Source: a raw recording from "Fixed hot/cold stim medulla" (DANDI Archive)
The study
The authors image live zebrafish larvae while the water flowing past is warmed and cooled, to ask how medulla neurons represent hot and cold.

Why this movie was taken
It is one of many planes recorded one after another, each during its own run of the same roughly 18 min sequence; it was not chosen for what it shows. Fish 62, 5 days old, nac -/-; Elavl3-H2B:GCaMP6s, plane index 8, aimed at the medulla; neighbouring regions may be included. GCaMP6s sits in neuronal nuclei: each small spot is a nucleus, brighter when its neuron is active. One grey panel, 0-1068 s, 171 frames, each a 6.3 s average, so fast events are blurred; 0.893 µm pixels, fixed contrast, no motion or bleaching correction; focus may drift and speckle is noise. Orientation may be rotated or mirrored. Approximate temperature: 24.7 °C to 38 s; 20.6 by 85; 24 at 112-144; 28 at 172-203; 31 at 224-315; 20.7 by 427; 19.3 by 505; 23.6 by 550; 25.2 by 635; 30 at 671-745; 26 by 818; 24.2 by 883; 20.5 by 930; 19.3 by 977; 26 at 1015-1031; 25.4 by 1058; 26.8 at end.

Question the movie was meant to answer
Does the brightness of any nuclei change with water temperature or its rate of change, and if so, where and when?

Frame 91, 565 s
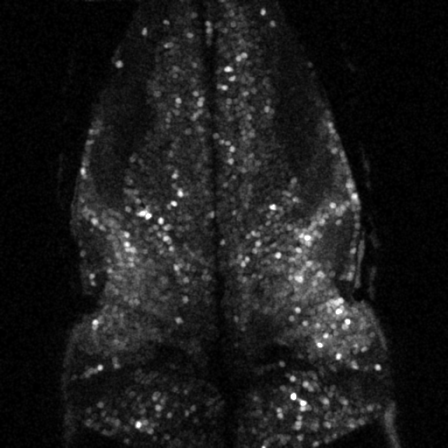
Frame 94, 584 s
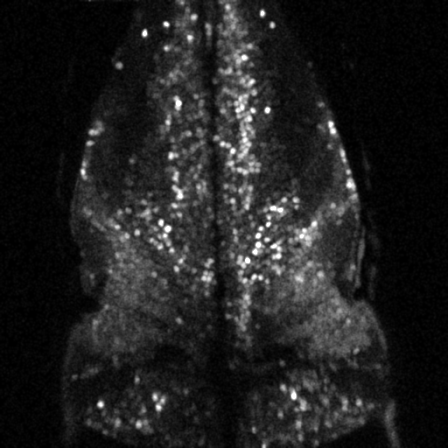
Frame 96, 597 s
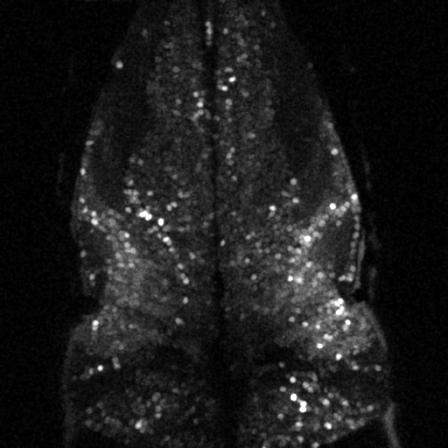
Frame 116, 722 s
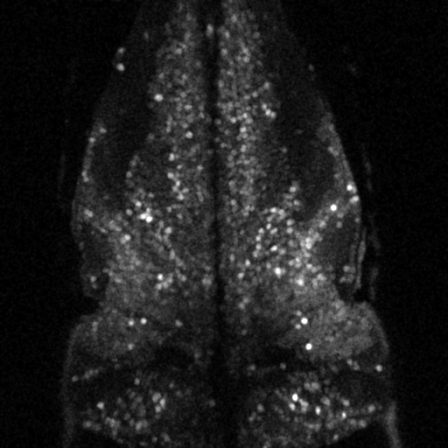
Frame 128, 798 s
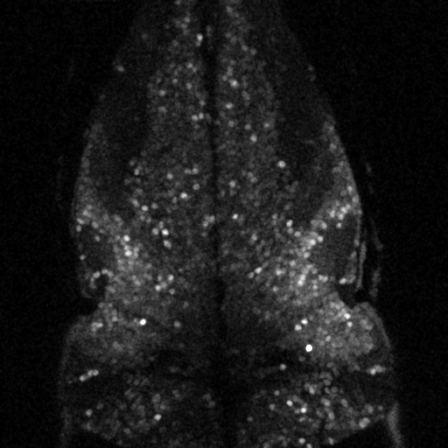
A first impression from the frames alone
The same temperature gives different activity depending on thermal history: the oblique row is active after rewarming from cold and weak when that temperature is reached by cooling. Seen: the row is bright at 565-635 s (about 24-25 °C, warming after deep cold) and again at 1037 s (about 26 °C, after the next cold). It is weak at 25-57 s before the large swings, at 823 s (about 26 °C, cooling from heat) and at 854-880 s (about 25-24 °C). It is also active in the heat. Inference: these neurons may carry a relief-from-cold or warming-history signal, or a persistent behavioural state, and not temperature itself. After the short first cold (119-151 s) the row was only modestly active, so long cold, prior heat or a temperature nearer 26 °C may be needed. The main confound is depth: the plane may follow thermal history with its own hysteresis.

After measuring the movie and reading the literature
Warming-history signal in hindbrain row, confounded by focus
In one recording of one zebrafish larva, a row of hindbrain nuclei is brighter near 25 °C after rewarming from cold than after cooling from heat, but the imaged depth probably shifts with thermal history too, and no other movie repeats the full pattern.

The full pattern occurs in 1 of 6 movies, and the test that would settle it, depth registration, cannot be run with these data.

In plane 8 the observation is there. As water slowly warms through 24-26 °C after deep cold, nuclei along the lateral hindbrain neuropil margin are bright; passing the same temperatures from the hot side they are dim. Among nuclei chosen only by brightness in heat, 16 of 22 on the left and 21 of 24 on the right are brighter after rewarming. It is therefore bilateral. The third rewarm is clear only in nuclei chosen from the second (12 of 14 left), weak under heat-only selection, and absent on the right in an unselected band. Two of 11 hand-picked nuclei go the other way. Heat drives the row equally, so 'relief from cold' does not fit.

The reader's worry about focus is well founded. In plane 3 of the same fish, fine texture resembles plane 2 in warmed and rewarmed epochs, and plane 4 before the swings, in cold and after cooling from heat; at about 24.8 °C the two histories do not overlap. That plane 8 moves likewise is inferred from its texture. The rewarmed-versus-cooled contrast, and that with the opening baseline, therefore cannot be read as pure activity. Averaging over 6.3 s could also turn motor bursts into steady brightness.

One comparison is less exposed. After the short first cold, temperature and texture resemble the start of the second rewarm, yet the left row is about half as bright; heat-only selection agrees, and 8 of 11 hand-picked nuclei are individually brighter. The right side overlaps. Longer cold, earlier heat, slow warming or arousal after the events at 534 and 584 s are untested causes. Against any general rule, right-side rows in planes 2 and 4 show the opposite difference. Temperature relative to its running mean predicts the right row moderately (cross-validated about 0.5) and the left poorly (at most 0.17).

Repetition fails: 0 of 5 other movies. One of 6 rows in planes 2-4 leans the same way (p=0.052), no brighter than baseline; those planes are not adjacent to plane 8. Two other fish disagree in direction.

No source paper was found (ten searches). Zebrafish neurons sensitive to heating rate and slow temperature change are known (PMC10310322); only the minutes-long effect in this row would be new, and it rests on one plane. I judge it most likely warm adaptation enlarged by a history-linked focal shift. Decisive data would be volumetric imaging with a calcium-insensitive marker, repeated cold steps and tail recording.

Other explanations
A. Depth change alone (about 30%). For: history-locked shift seen in plane 3; different nuclei visible at 823-850 s; some centroids move 2-3 px as nuclei vanish. Against: the texture-matched 24 °C difference on the left; adding texture to the running-mean model raises R2 modestly (left 0.37 to 0.45, right 0.65 to 0.66), although texture alone gives left 0.27, far more than temperature's 0.04. Stable centroids do not exclude axial movement.
B. Motor or arousal state (about 15%). For: the rise surrounds column events at 534 and 584 s, and left and right partly alternate at 565-600 s. Against: row versus right column correlates -0.36 at lag 0 and near 0 afterwards, though row versus right/left column ratio is weakly positive at every lag (0.16-0.30). No tail record, so untested.
C. Specific relief-from-cold signal (about 5%). Against: equally bright in heat.
D. Bleaching or global brightness: unlikely; the rise is late and reversible. All-nuclei mean differs slightly (8.0 vs 6.8, p=0.013).
E. Processing: the movie is a single plane, not a projection. Averaging 15 raw frames and 0.8 px smoothing blur bouts and could turn brief motor bursts into apparent steady brightness; fixed contrast rules out frame-by-frame rescaling. Lack of z correction is the main raw-data risk (A).

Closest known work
Nearest: PMC10310322 (opened, passages). Larval zebrafish with nuclear GCaMP6s under random heat stimuli. It cites earlier neurons computing rate of temperature change and neurons consistent with integrating temperature fluctuations, and reports a hindbrain heating-rate cluster, a cold-excited cluster, slow receptive fields and mixed-selectivity neurons. Same: temperature responses depend on recent change. Different: 10 s modelled history; no long cold step or loop at 25 °C in the passages read. Left as new, if real: a minutes-long effect in this row, seen in one plane of one fish. PMC12151342 (opened): swim initiation depends on absolute temperature and its change; neural responses modelled. PMC11332243 (opened): temporal thermal contrast in human sensation; analogy only. PMC5608914 (opened): hindbrain oscillator in rhombomeres 2-3, period about 20 s; bears on rival B.

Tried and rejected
Selecting on the rewarm epoch is partly circular; heat-only selection used for the main counts. A fixed band without activity selection gives smaller differences: left 17.9 rewarm vs 9.1 cooled, right 8.8 vs 4.2, and third rewarm on the right is 5.6 vs 6.2, reversed. Brain-outline area as a depth proxy: rejected because activity changes it. Texture-matched frames: 3 rewarm (19.8) vs 7 cooled (7.0), too few. Medial column as a motor proxy did not explain the row.

